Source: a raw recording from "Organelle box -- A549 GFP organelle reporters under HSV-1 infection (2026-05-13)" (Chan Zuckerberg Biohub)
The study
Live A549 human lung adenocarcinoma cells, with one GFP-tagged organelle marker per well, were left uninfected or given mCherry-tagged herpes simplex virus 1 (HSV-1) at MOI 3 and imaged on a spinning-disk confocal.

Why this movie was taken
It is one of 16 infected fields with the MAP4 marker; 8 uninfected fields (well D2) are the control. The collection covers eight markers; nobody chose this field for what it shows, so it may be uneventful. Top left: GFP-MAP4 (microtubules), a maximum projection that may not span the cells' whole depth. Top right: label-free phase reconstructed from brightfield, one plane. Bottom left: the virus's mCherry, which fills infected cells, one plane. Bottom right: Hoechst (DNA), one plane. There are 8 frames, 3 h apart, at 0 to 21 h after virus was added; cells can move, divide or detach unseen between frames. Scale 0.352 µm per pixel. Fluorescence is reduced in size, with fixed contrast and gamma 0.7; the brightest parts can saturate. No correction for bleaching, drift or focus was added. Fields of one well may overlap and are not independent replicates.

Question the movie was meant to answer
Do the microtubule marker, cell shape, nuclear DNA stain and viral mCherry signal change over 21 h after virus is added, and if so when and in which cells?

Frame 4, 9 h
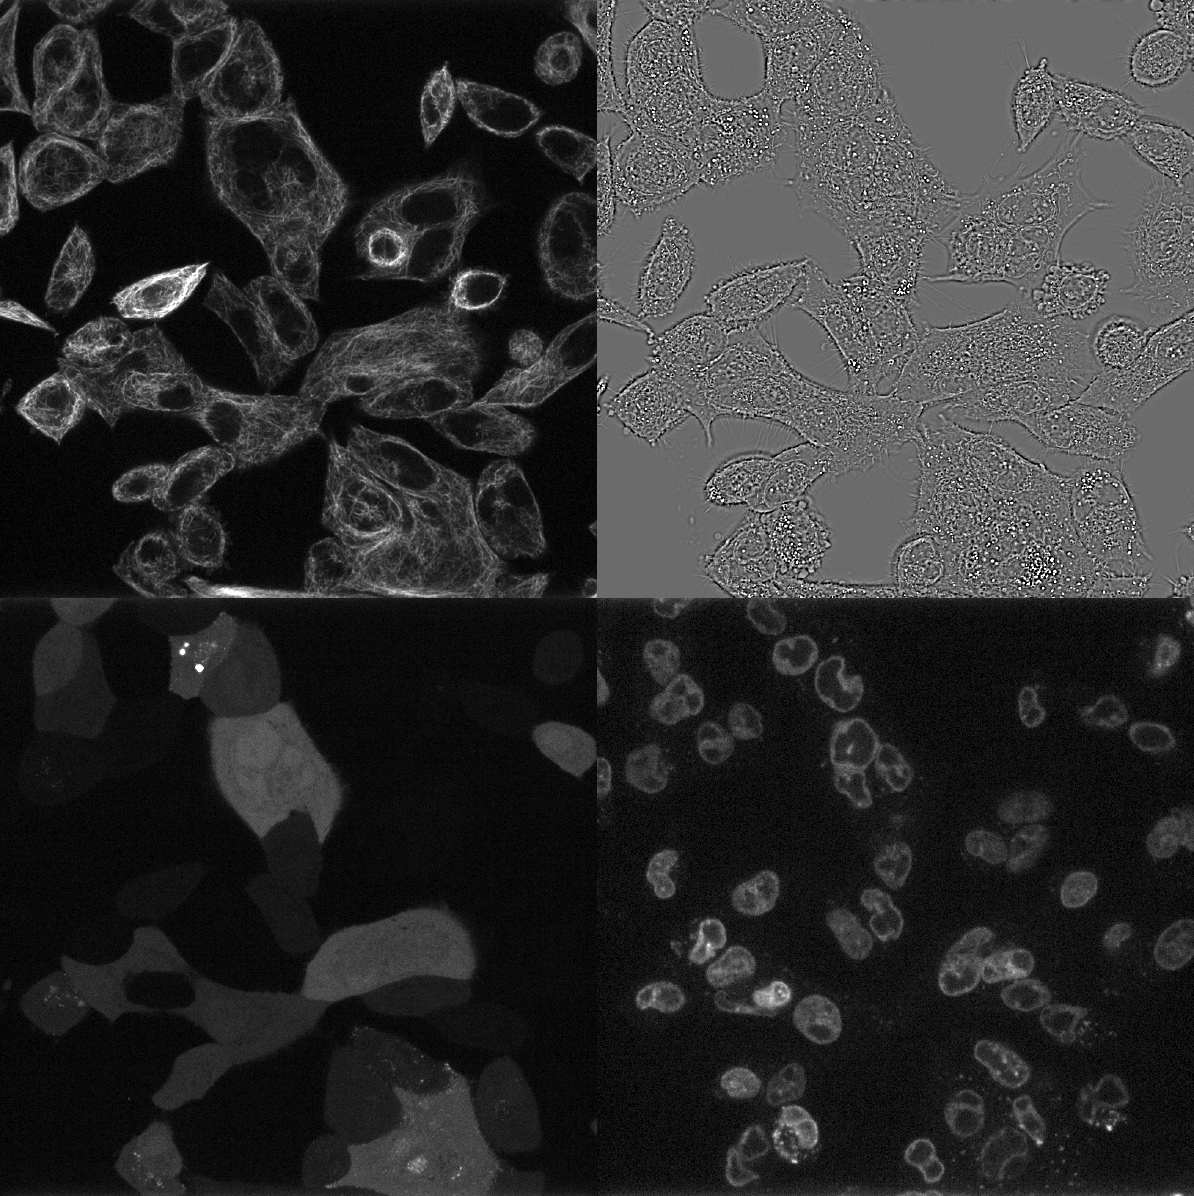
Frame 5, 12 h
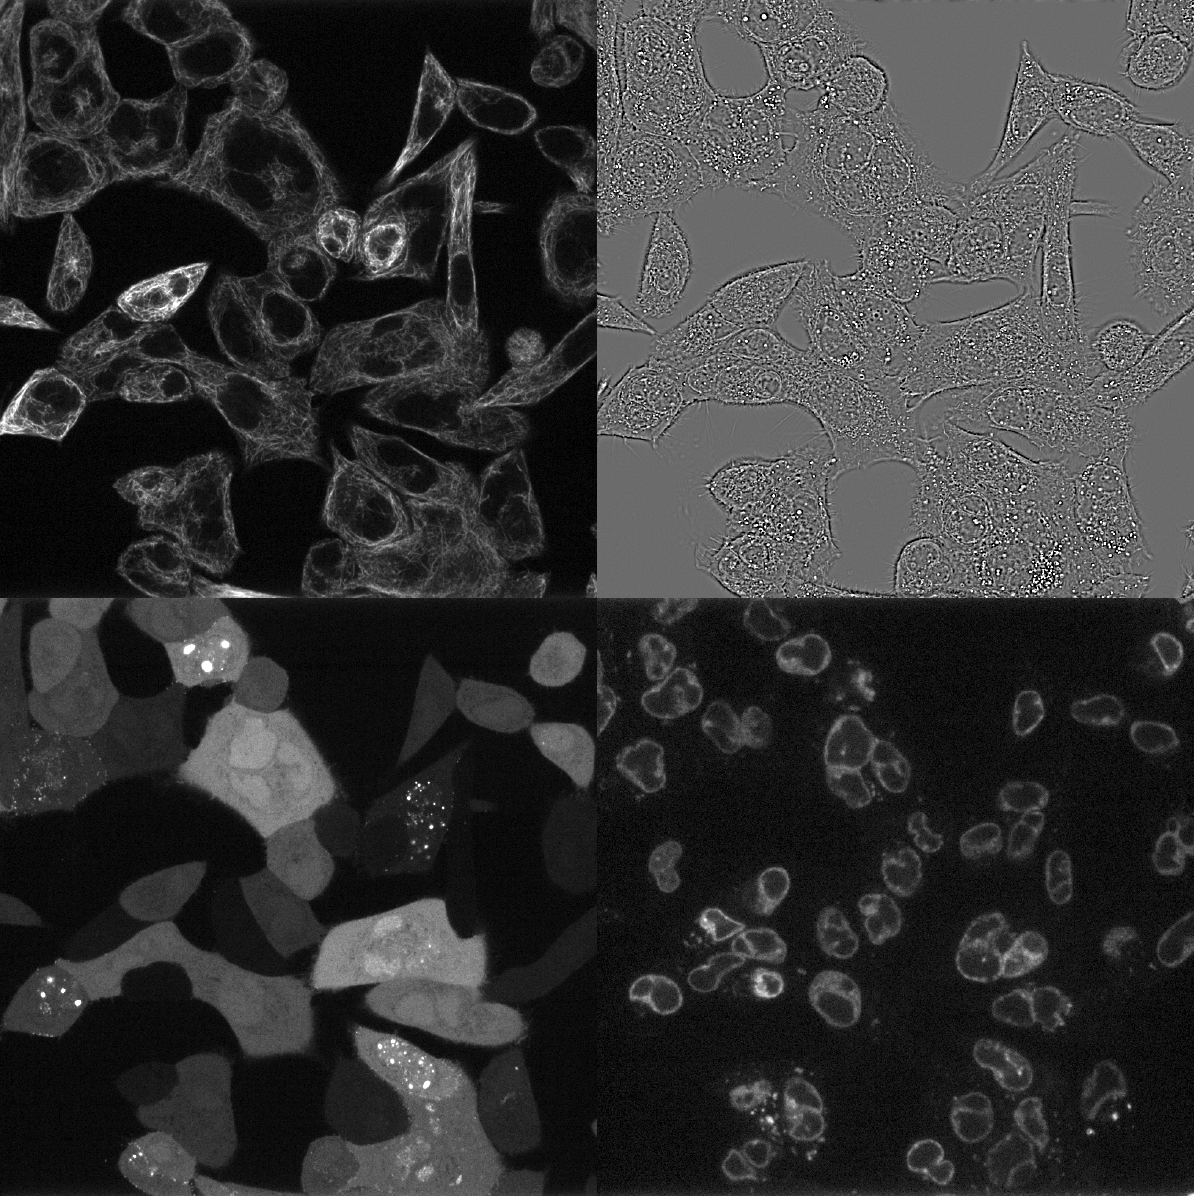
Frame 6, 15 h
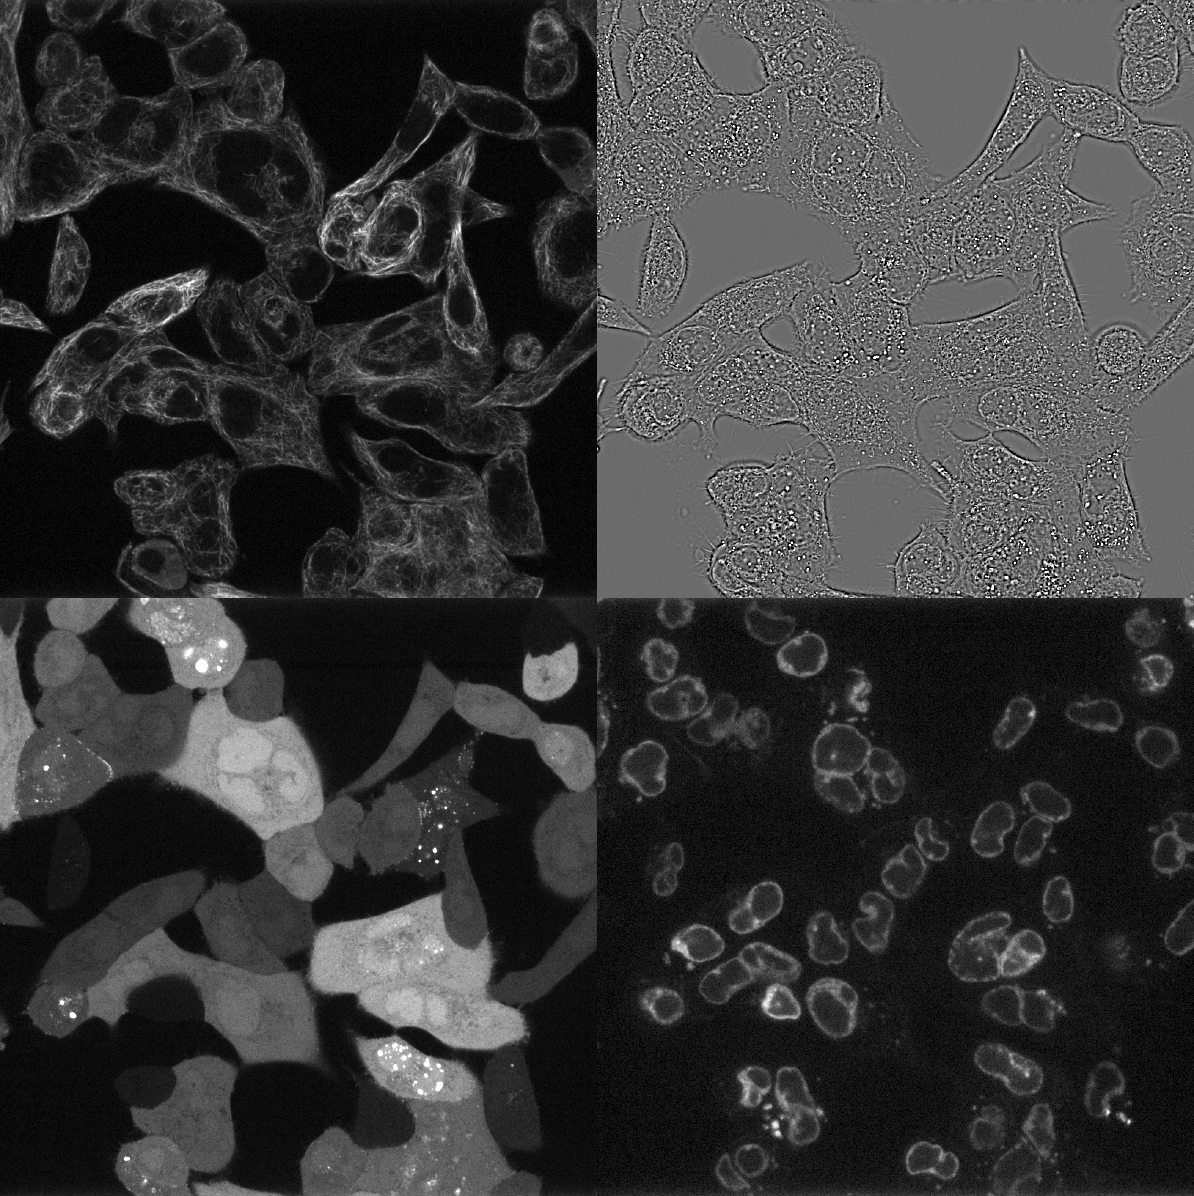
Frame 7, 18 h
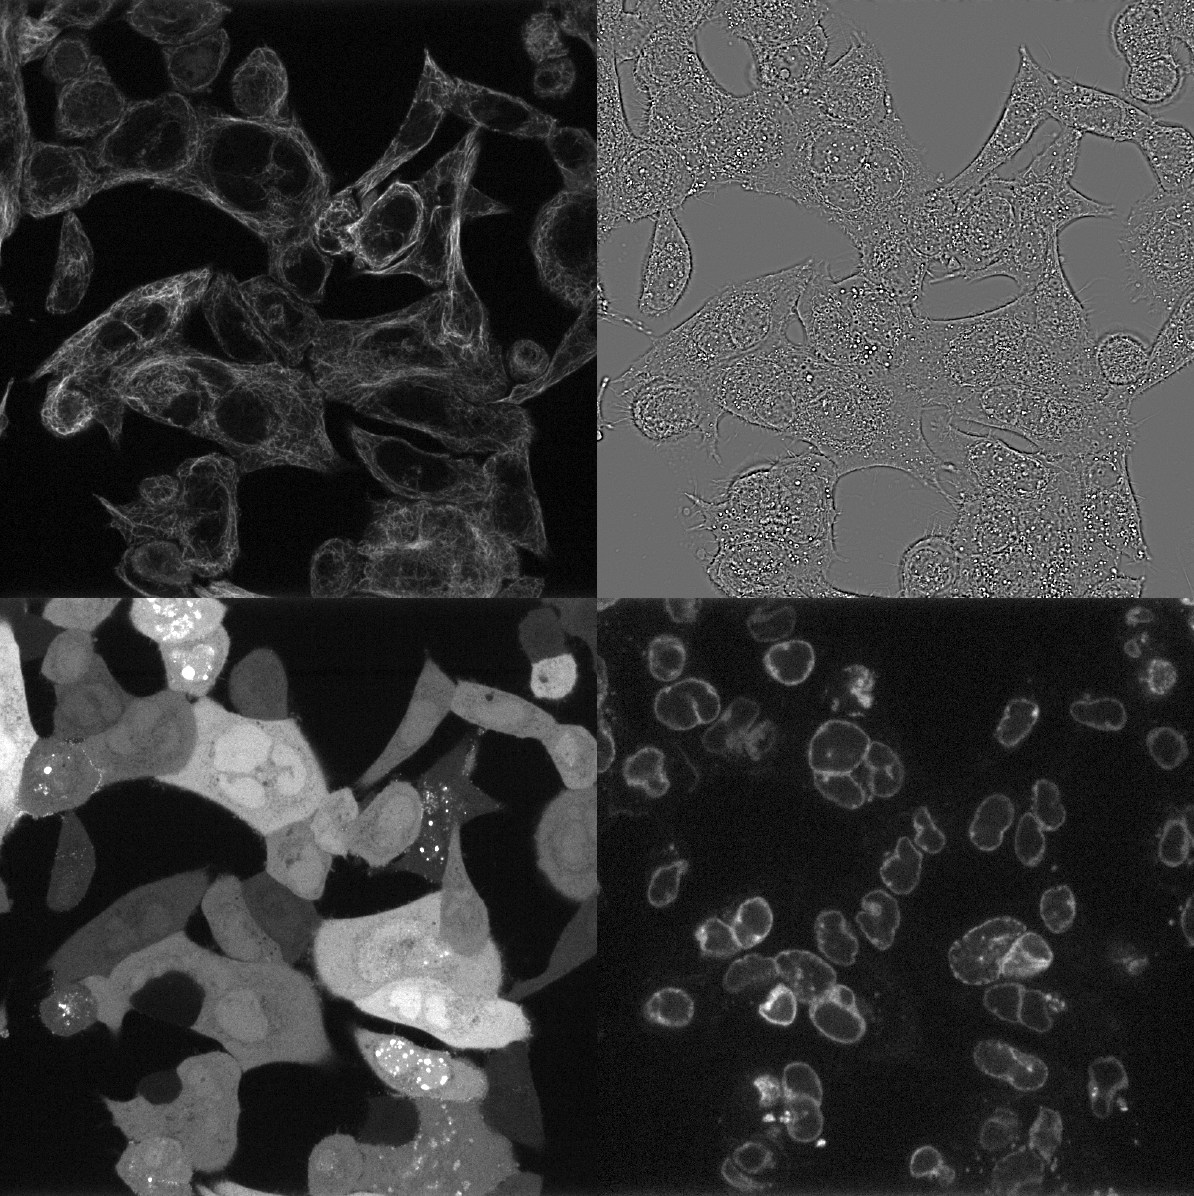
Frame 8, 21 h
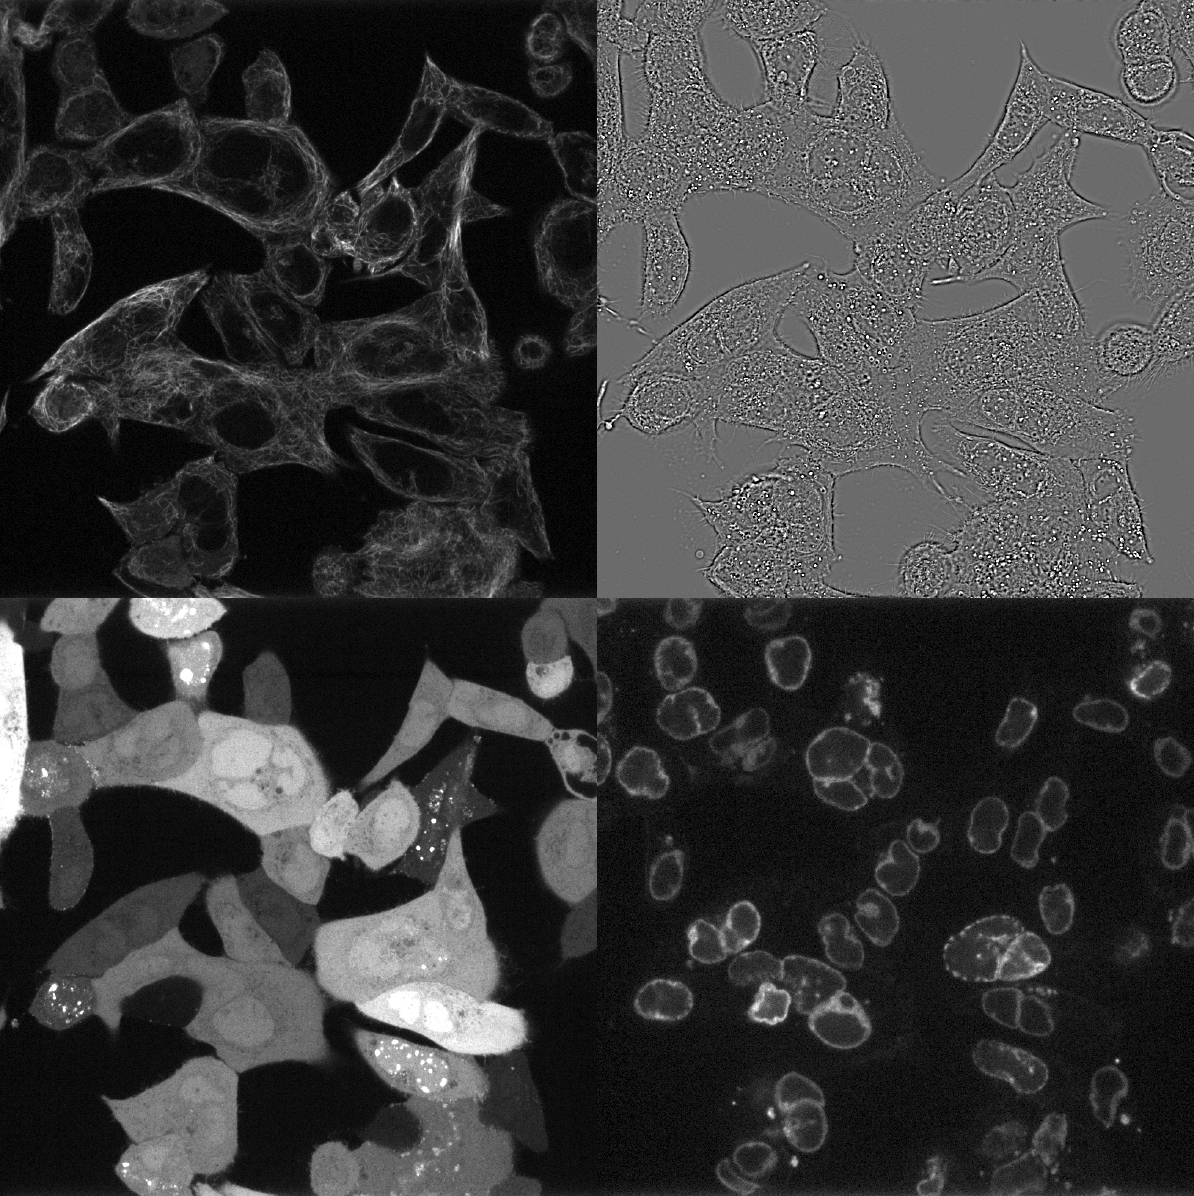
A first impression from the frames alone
Bright mCherry puncta define a distinct cell class, even where diffuse mCherry remains low. Most strong expressers have smooth mCherry, whereas a few cells hold many bright puncta. The right-of-centre example stays dim in diffuse signal from 12 to 21 h while its puncta persist and adjoining cells brighten. This separates puncta from expression level. mCherry can survive in acidic compartments, so these cells might be clearing viral or reporter protein by autophagy or endocytosis. Aggregates, assembly sites and engulfed debris from infected cells are alternatives.

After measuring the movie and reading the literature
Bright viral spots lie mostly in cell nuclei
In about a fifth of herpes-infected nuclei the viral red label gathers into bright spots that only weakly follow the smooth red signal, and in 22 of 25 spotted cells at 18 h the spots were concentrated in the nucleus, which argues against lysosomal clearance; what the label is attached to is untested.

Needed but unavailable: a capsid stain, a lysosome stain and the reporter's sequence. One test also went partly against the first reader. My first spot detector missed spots in bright nuclei; after correction, spot number correlates weakly with diffuse mCherry at 12 and 15 h (0.29, 0.30), and not significantly at 18 and 21 h (0.14, 0.07).

Herpes simplex virus copies its DNA and builds capsids in the nucleus, then sends them through the cytoplasm. The first reader saw bright mCherry spots in some infected cells and suggested lysosomal clearance.

The spots are real. They are absent at the start, faint at 6 h, and number about 80-120 in the main field from 12 h; two uninfected fields gave at most one detection per frame. Three of three other infected fields, all from the same well, contain them. Three or more foci occur in 18-22% of 127-141 nuclei per time. Of the brightest quarter, 16-19 of 32-36 nuclei have none, while 7 of 34 in the dimmest quarter have three or more at 18 h. So amount alone does not explain spots, but a distinct class is unproven. The right-of-centre cell is dim only by comparison, rising 3.5-fold from 12 to 21 h.

Clearance is poorly supported. Large spots in the upper pair and in the cell below the centre overlie nuclei whose Hoechst has moved to the rim. Per cell, spots were concentrated in the nucleus in 16/19, 20/23, 22/25 and 22/25 spotted cells at 12-21 h; cells recur between times, and distant cytoplasmic spots were not counted. Pooled by spot, C_2_14 at 21 h showed no excess. These are single planes, so projection did not create the overlap, though axial blur may add some. Small spots also lie in cytoplasm, on the nuclear rim and at cell edges.

The pattern resembles HSV-1 with fluorescent VP26, with single, grainy or aggregated nuclei and cytoplasmic capsids. I infer capsid-like structures and aggregates carrying mCherry (60-65%). A mixed reporter population would explain coexisting smooth cells, as in a deliberate pseudorabies mixture, at 35-40%. A single reporter condensing in some cells is the main rival (30%). One multinucleate group with a spotted nucleus beside a nearly smooth one complicates both.

The record names no fusion partner and no paper was found. Sequencing the reporter in plaque isolates, with VP5 and LAMP1 staining, would decide. Total mCherry in these movies should not be read as one uniform measure of infection.

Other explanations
1. One mCherry reporter that condenses or aggregates in nuclei of only some cells, by cell state or viral stage (about 30%). For: foci enlarge, some coincide with phase-dense bodies, weak positive correlation with diffuse signal at 12-15 h. Against: about half of the brightest nuclei have no spots; near-zero-diffuse cells have many.
2. Autophagy, endocytosis or lysosomal clearance (about 5% as main cause; may explain some cytoplasmic dots, which are a minority near nuclei). For: mCherry survives acid. Against: nuclear concentration in 22/25 cells; in the six cells measured, diffuse signal was not first bright and then cleared, though the cell below the centre dipped from 0.301 to 0.255 between 15 and 21 h.
3. Engulfed debris from neighbours (about 3%). For: some first dots lie at a boundary with a spotted cell, which also fits incoming tagged virions. Against: nuclear location.
4. Autofluorescence, bleed-through or detector artefact (<2%). Against: controls empty; spots persist. Saturation flattens peaks but does not create them.
5. Puncta scale simply with expression: not supported, but a weak positive relation at 12-15 h cannot be dismissed.

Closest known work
Nearest: PMC3432071 (opened at passages): HSV-1 VP26 fusions give single, grainy and aggregated nuclei plus cytoplasmic capsids; same patterns. Differs: identified fusion viruses, mostly fixed cells, no smooth-reporter cells beside punctate ones; mRFP-VP26 aggregated least.
PMC3116869 (opened at passages): pseudorabies dual infection; VP26-mRFP marks nuclei, then cytoplasmic puncta, while a dTomato virus fills the cell. Same two-pattern logic; differs in virus, neurons and a deliberate mixture.
PMC5977239 (opened at passages): HSV-2 VP26-mNeonGreen shows nuclear, cytoplasmic and membrane signal; notes that some earlier tags aggregated or reverted to non-fluorescent virus.
PMC9241892 (opened at passages): HSV-1 mRFP-VP26 capsids counted in cells; stocks checked for reporter fidelity.
PMC4810564 (opened at passages): HSV-1 mCherry-3xNLS and PRV mRFP-VP26 reporters in superinfection.
PMC11311385 (abstract opening only): HSV-1 xenophagy; not tested here.
Left as new: only the live coexistence of smooth, spotted and mixed cells under one nominal mCherry HSV-1 in A549 cells.

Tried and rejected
A fixed-threshold count picked up texture in bright cells, and a blob mask picked up cell edges. The annulus-contrast detector fixed edges but spot injection showed it misses spots in bright nuclei, so its near-zero and negative correlations are withdrawn as evidence of independence; an absolute threshold gives weak positive correlations. Pooled spot location was replaced by a per-cell test. Hoechst rank of interior nuclear spots was 0.51 (n=720): no preference for DNA-poor areas, which gives no support for a specific compartment within the nucleus. A background box for C_2_15 contained spots and was not used. GFP is a maximum projection, but spots were measured in mCherry and Hoechst, each a single plane, so projection cannot create the overlap; axial blur could still place some spots above or below a nucleus inside its outline. Downsizing may merge spots and gamma was inverted before measuring.

